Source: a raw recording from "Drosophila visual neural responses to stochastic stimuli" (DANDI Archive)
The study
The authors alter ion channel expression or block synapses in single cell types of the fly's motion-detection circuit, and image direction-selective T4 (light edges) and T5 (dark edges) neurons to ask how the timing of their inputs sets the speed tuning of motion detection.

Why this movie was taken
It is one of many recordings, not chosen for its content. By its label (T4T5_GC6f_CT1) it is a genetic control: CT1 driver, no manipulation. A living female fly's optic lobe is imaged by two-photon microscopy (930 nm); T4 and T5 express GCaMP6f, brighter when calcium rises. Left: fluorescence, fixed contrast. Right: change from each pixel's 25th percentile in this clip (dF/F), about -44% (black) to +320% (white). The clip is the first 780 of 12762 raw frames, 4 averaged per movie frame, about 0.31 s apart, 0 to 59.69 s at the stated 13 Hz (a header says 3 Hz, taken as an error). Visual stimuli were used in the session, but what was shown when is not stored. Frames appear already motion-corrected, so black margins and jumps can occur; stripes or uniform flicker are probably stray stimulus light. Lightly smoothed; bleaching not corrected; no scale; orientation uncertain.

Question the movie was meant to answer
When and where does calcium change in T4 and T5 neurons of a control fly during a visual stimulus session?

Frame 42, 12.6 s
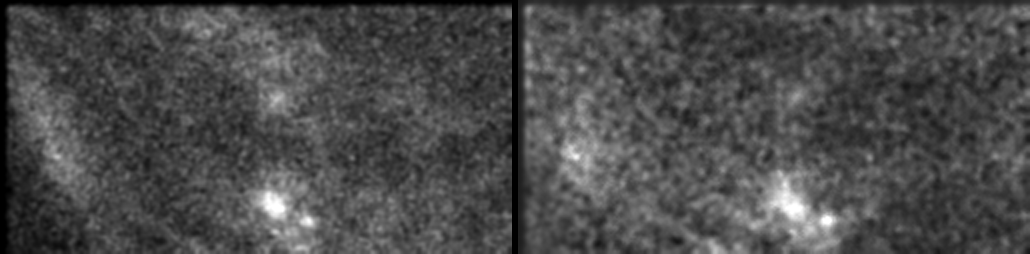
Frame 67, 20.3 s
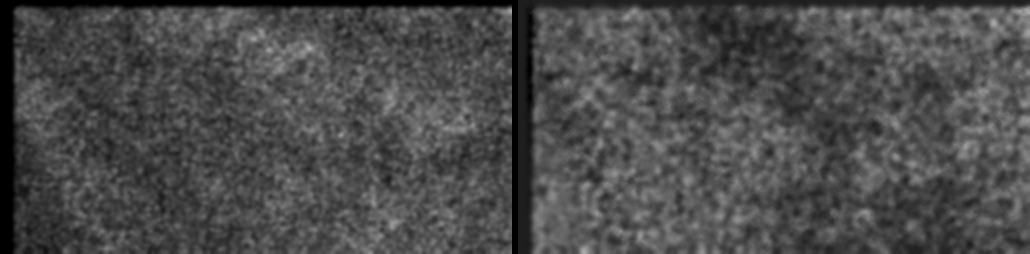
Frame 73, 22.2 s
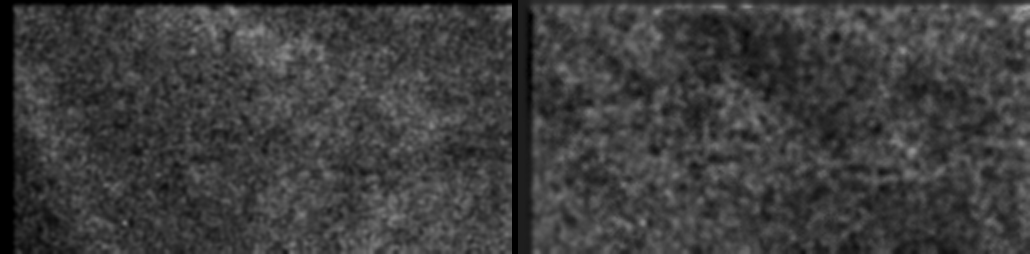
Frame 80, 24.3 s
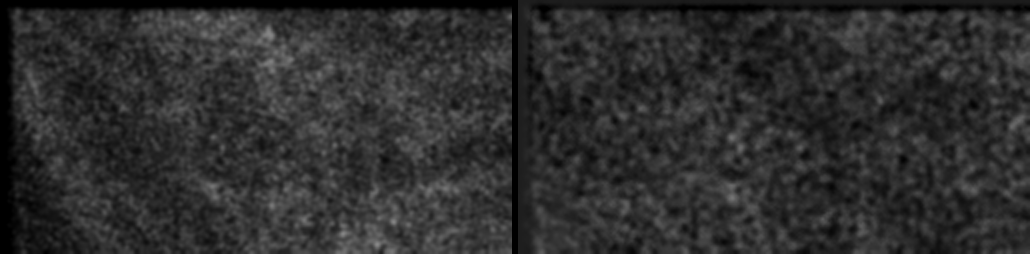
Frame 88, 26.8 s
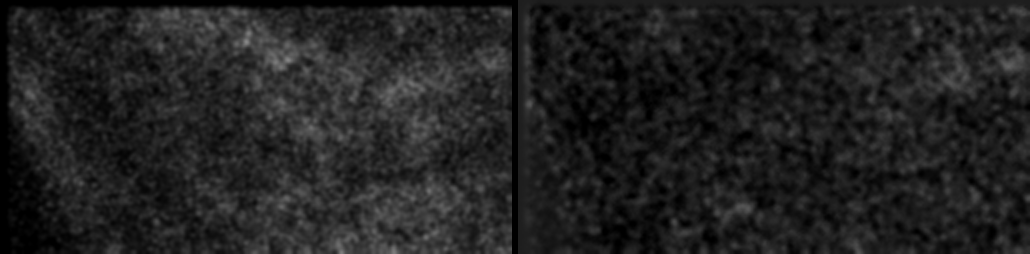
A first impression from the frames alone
The outer band joins the strong responses to both light rises but is not seen to join those to either fall. Seen: the outer band rises with the inner cluster at 12.6 s and strongly at 34.5-35.1 s, both while stray light rises. It shows no clear rise at 47.4 s, and none was noted at 24.6-25.2 s, although inner-band sites respond in both falls. Established: T4 prefers light edges and T5 dark edges, and dendritic layers mix direction subtypes. Inference: the outer band may be the T4 dendritic layer (medulla layer 10), which could respond to light edges in either direction; a single lobula plate layer should prefer one. Weakening this, the band also rises around 30.5-32.3 s and for one frame at 53.5 s with the display apparently dark, and only two rises and two falls were seen.

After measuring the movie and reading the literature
Outer fly motion layer prefers light edges
In one fly's motion-detecting tissue, an outer layer lit up strongly both times the stray screen light rose and at most faintly both times it fell, as expected if it holds the input branches of cells that detect moving light edges, though its identity was not tested directly.

What could not be tested comes first. There was no z-stack, T4-only line or stimulus timing, and each clip holds only two darkenings. The identity of the outer band is therefore inferred from how it behaves.

T4 and T5 cells share a label here but keep their input branches apart: T4 in the innermost medulla, T5 in the lobula. Their outputs mix in the lobula plate, where each layer serves one direction. A layer that answers light edges in opposite directions, and hardly dark ones, should be T4 dendrites.

In the main movie the outer band responds in 2 of 2 brightenings (0.93 and 2.26) and clearly in 0 of 2 darkenings (0.22 and 0.10; quiet stretches 0.12-0.14). No outer tile of 18 passes threshold in a darkening, while 29 of 344 other tiles do. Changing background and detrending does not alter this. A faint response to the first darkening remains possible.

The activity travels down the band in the first brightening and up it in the second. Inner tissue sweeps one way in the first brightening and darkening and the other way in the second pair. The dark phases thus seem to cover the same directions.

Across the four flies with a measurable band, the smallest rise beats the largest fall in three. The fourth, a second control, responds only to the second rise. The opposed sweep is clear in two flies, weak in one and absent in one. Both manipulated flies also show some dark response, so the band prefers light edges and does not exclude dark ones. In two flies the band is no more light-biased than other tissue. The band is also active at other times, including one event in the main movie larger than the first brightening response.

Could processing have made this? Averaging four raw frames (0.31 s) blurs timing but treats rises and falls alike. Clipping at the fixed contrast would shrink bright rises, not create them. The change panel was not used. Hand-drawn outlines and windows chosen after seeing the data are a risk, reduced by the full-range test. The excerpt (780 of 12762 frames) limits the count to two falls. Focus drift was not measured.

I put T4 dendrites at about 75%. The nearest paper opened, PMC10673857, already shows T4 dendrites in the medulla preferring light edges, from a shared T4/T5 driver. PMC7069908 states the polarity rule. The source paper could not be opened. Nothing new is claimed.

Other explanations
Alternatives to the T4 dendrite layer:

1. Lobula plate layer, about 9%. It should respond to both polarities of one direction. In the main movie 12 inner tiles pair rise 1 with fall 1, 12 pair rise 2 with fall 2 (one does both), and none pairs only opposite directions. The band does neither. Against this contrast, 14 inner tiles also respond to both rises and neither fall, and in 15983311 99 do, so the pattern is not unique to the band.

2. Lobula T5 dendrites, about 3%. They should prefer falls.

3. Another labelled structure or out-of-plane signal, about 8%. Untested.

4. Motion or focus change, about 3%. In-plane shifts are under about 0.5 px SD in the main movie, but focus was not measured. Motion does weaken 15982962.

5. Stray stimulus light, about 2%. The band event lasts 3-5 frames on a ramp of about 20, and survives subtraction.

Not exclusive of the above:
- General light bias of the tissue. Median index of responsive tiles is 0.78 in the band and 0.58 elsewhere in the main movie, and 0.44 against 0.43 in 15983311. With two falls per fly, a weak dark response is easily missed.
- Full-field brightening instead of moving edges. The opposed sweeps in the main movie and 15983435 speak against it.

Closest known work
Nearest: PMC10673857 (opened, passages). Longden and colleagues imaged T4 dendrites in the medulla and T5 dendrites in the lobula from a shared driver line; T4 regions responded preferentially to ON-motion edges and T5 regions to OFF-motion. Same: light-edge preference of a dendritic layer in a shared T4/T5 line. Differs: expanding discs, jRGECO1a, anatomy known. Nothing is left as new apart from the recording itself.

PMC7069908 (opened, passages): review of Maisak 2013; T4 responds strongly to moving ON edges with little or no OFF response, T5 the reverse; one direction per lobula plate layer. Differs: cell-type-specific lines.

PMC5737883 (opened, passages): T4 and T5 dendrites of one subtype imaged separately in medulla and lobula. Differs: reverse-phi stimuli.

PMC5582866 (opened, passages): T4 dendrites in the most proximal medulla layer; directional tuning. Differs: question asked.

PMC13211874 (opened, passages): T4/T5 GCaMP6f with C2/C3 block. Less close.

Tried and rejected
- Fixed background boxes: in 15983311 and 15982816 they lay on responsive tissue and created false dips. Replaced by a low percentile.
- 'Light edges only': rejected because of fall responses in 15983435 and 15983311 and a possible faint one in the main movie.
- 'More light-biased than other tissue in every fly': rejected. Shifted outlines with a higher score, by minimum rise minus maximum fall: 0 of 26 main, 8 of 30 in 15982962, 20 of 27 in 15983311, 0 of 28 in 15983435. By index: 0, 4, 11 and 3.
- 'Opposite sweep in every fly': rejected because of 15983311.
- 'Active only at the rises': rejected.
- 15982962 as a full repeat: rejected; its rise 1 does not exceed quiet windows.
- The a check printout was cut off in 15983435, so its full-range figures are only partly available; a check and 25 values are used.

